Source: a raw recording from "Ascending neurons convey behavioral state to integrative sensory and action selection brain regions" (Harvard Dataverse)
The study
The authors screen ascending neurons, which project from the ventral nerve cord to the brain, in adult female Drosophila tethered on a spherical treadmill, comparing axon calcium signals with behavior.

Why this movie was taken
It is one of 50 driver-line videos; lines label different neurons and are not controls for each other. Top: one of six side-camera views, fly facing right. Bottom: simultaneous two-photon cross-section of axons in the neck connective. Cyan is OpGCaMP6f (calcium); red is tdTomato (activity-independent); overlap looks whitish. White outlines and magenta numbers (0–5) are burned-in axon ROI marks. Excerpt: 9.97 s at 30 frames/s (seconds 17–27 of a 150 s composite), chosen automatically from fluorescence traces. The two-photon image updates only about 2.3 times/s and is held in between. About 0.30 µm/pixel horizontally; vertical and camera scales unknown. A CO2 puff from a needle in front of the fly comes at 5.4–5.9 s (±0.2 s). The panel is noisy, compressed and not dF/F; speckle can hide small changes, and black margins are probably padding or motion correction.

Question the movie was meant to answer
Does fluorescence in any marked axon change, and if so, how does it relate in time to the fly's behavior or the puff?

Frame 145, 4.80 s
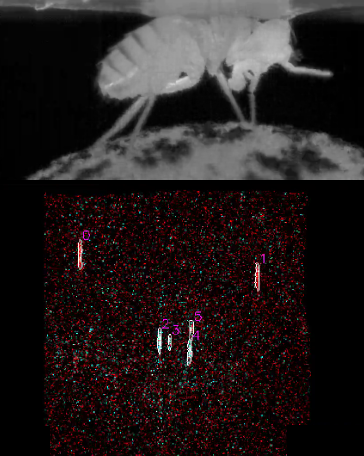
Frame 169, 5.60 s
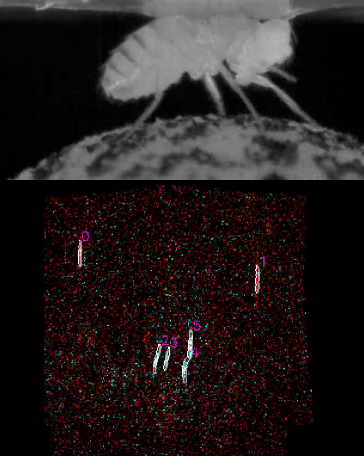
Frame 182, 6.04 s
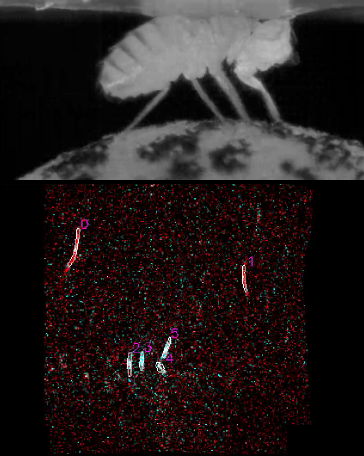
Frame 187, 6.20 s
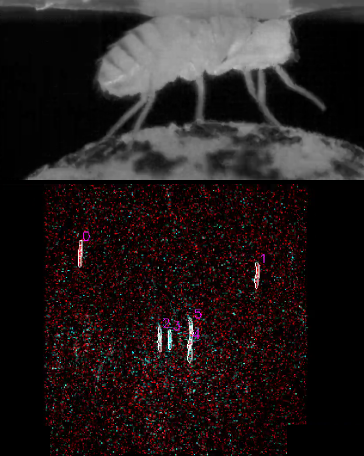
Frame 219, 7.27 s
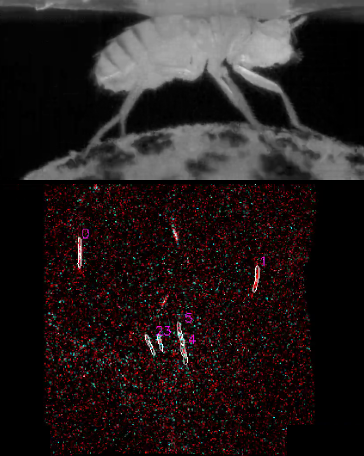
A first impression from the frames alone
Axon 3 (with 5) has a two-second calcium burst around the CO2 puff, backward walk and turn. Seen: axon 3 is dim during forward walking. Its GCaMP rises in the image shown from 5.30 s, is strongest at 5.77-6.20 s, has fallen a lot by 7.07 s and is dim again by 8.37 s. At the peak its tdTomato does not rise with it, and the burst is still there at 6.20 s when the connective is straight, so movement alone is an unlikely cause. Axon 5 follows less cleanly. Inference: these neurons could report the puff (odour or air touch), backward stepping, or an abrupt change of action. Earlier camera-side turns near 0.9 and 2.9 s brought no such burst, which argues against turning alone.

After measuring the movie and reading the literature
Two neck axons flare once, at puff and reversal
In one fly, during one gas puff, two of six marked nerve fibres in the neck brightened together for about two seconds as the fly walked backward and then turned, but one event cannot show whether they signal the puff or the movement.

The cause of this burst cannot be settled here. The deciding tests are reversals without a puff and puffs without reversal in the same line, and none of the four other movies shows R85A11. What follows is one event in one fly.

Seen: a walking fly receives a CO2 puff from in front, stops, steps backward for about half a second and turns. Two of six marked neck axons brighten. Axon 3 rises from 76 +/- 27 to 167, 207, 200 and 171 in four consecutive images of 24, from 5.30 s; no other image exceeds 143. Its tdTomato stays within 1.2 SD of baseline at the peak. Axon 5 rises in step (ratio 0.60 to 1.24; r = 0.90 with axon 3, and about 0.72 outside the burst), with a slight tdTomato rise. Axons 2 and 4 beside them do not join.

Could the data make it? The window was chosen automatically from fluorescence traces, so a large event is expected and its coincidence with the puff carries less weight. The panel is one compressed optical section with display contrast, so amplitudes are not dF/F and bright pixels may be clipped. The connective tilts as the fly reverses, and axons 0 and 1 swing by up to 4 SD of their tight baselines in the same images. Yet axon 3's ratio is still maximal once the axons are straight, and R30A08 distorts without such a jump. I put artefact at 8%.

The ball helps with turning. A rotation fit finds net backward pitch only at 5.47-5.93 s, with the same sign for three assumed ball sizes and in a geometry-free test. Three similar turns without reversal gave no new burst, though the third came during the decay. Turning alone is thus a poor account.

It does not separate reversal from puff, which share the same half second. I lean barely to the reversal (42% against 38%; inference). Against any exclusive tuning, axon 3 and weakly axon 5 had a small bump at 4.63 s, in forward walking, and axon 5 remained raised until 8.6 s.

Nearest known is the source paper itself: SS36112 ascending neurons respond to gusts, not to backward walking or CO2, and puffs often evoke backward walking. The same laboratory earlier recorded synchronous moonwalker axons around reversals and leg pushes. I found no discussion of R85A11 in the text, but captions suggest its traces are plotted. What is left as new is small: a pointer to ROIs 3 and 5 of this line as a pair worth testing in the archived full trials.

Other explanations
(1) Response to the gust or CO2: about 38%. For: same timing, and the source paper has puff-responsive ANs (SS36112) that do not encode backward walking. Against: only the 4.63 s bump before the puff. Activity outlasting the puff is compatible with slow indicator decay.
(2) Arousal, action switching, or a reversal-plus-turn combination: about 12%. For: stop, reversal and turn follow within a second. Against: transitions into the early turns gave no burst. Not otherwise tested.
(3) Motion, focus or ROI artefact: about 8%. For: the connective tilts at 5.3-6.2 s; ROI 5 red rises z 1.5-2.1; ROIs 0 and 1 swing in the same images. Against: ROI 3 red does not rise with its cyan at peak; the axons are straight from 6.20 s with the ratio still maximal; ROIs 2 and 4 beside them show no such rise; R30A08 distorts without a jump.
(4) Turning alone: 3 of 3 turns without reversal gave no new burst; the third fell while the signal was decaying, so it is the weaker case.
(5) Pushing on the ball, as for dorsal moonwalker ascending neurons, was not tested here; included in the reversal share.
(6) The axons could be descending; the clip cannot tell.

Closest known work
Nearest, opened: PMC10076225 (the source). Puff-responsive ANs of SS36112 respond to CO2 and air puffs and not to backward walking; MANs encode pushing and backward walking. Same: assay, neck axons, puff with backward walking. Differs: other lines, statistics over events. Left as new: only that ROIs 3 and 5 of R85A11 behaved so once, which the authors' own figures probably already contain.
Opened: PMC6197219. Moonwalker descending neurons (left-right r = 0.93, 3 flies) become active before brief backward walking; dorsal moonwalker ascending neurons (r = 0.96, 5 flies) are active when the legs push down on the ball. Same: synchronous pair in the connective. Differs: other lines, hundreds of events.
Abstract only, not opened: PMC7710706 (leg-circuit targets of moonwalker descending neurons), PMC7605633 (larval ascending pair for backward crawling after aversive stimuli).

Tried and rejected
Horizontal ball flow alone could not separate backward walking from turning; replaced by a rotation fit and a left-right vertical-flow test. Yaw hit the search limit in 5% of frames; a wider range kept the pitch signs. The view of axon 5 as a doubtful follower: not supported, it follows clearly. Turning alone: 3 of 3 turns without reversal gave no new burst. Motion alone: judged unlikely, not excluded. Order of calcium, puff and reversal: cannot be resolved at 0.43 s per image and +/-0.2 s puff timing. Literature search for R85A11 found nothing on the line.

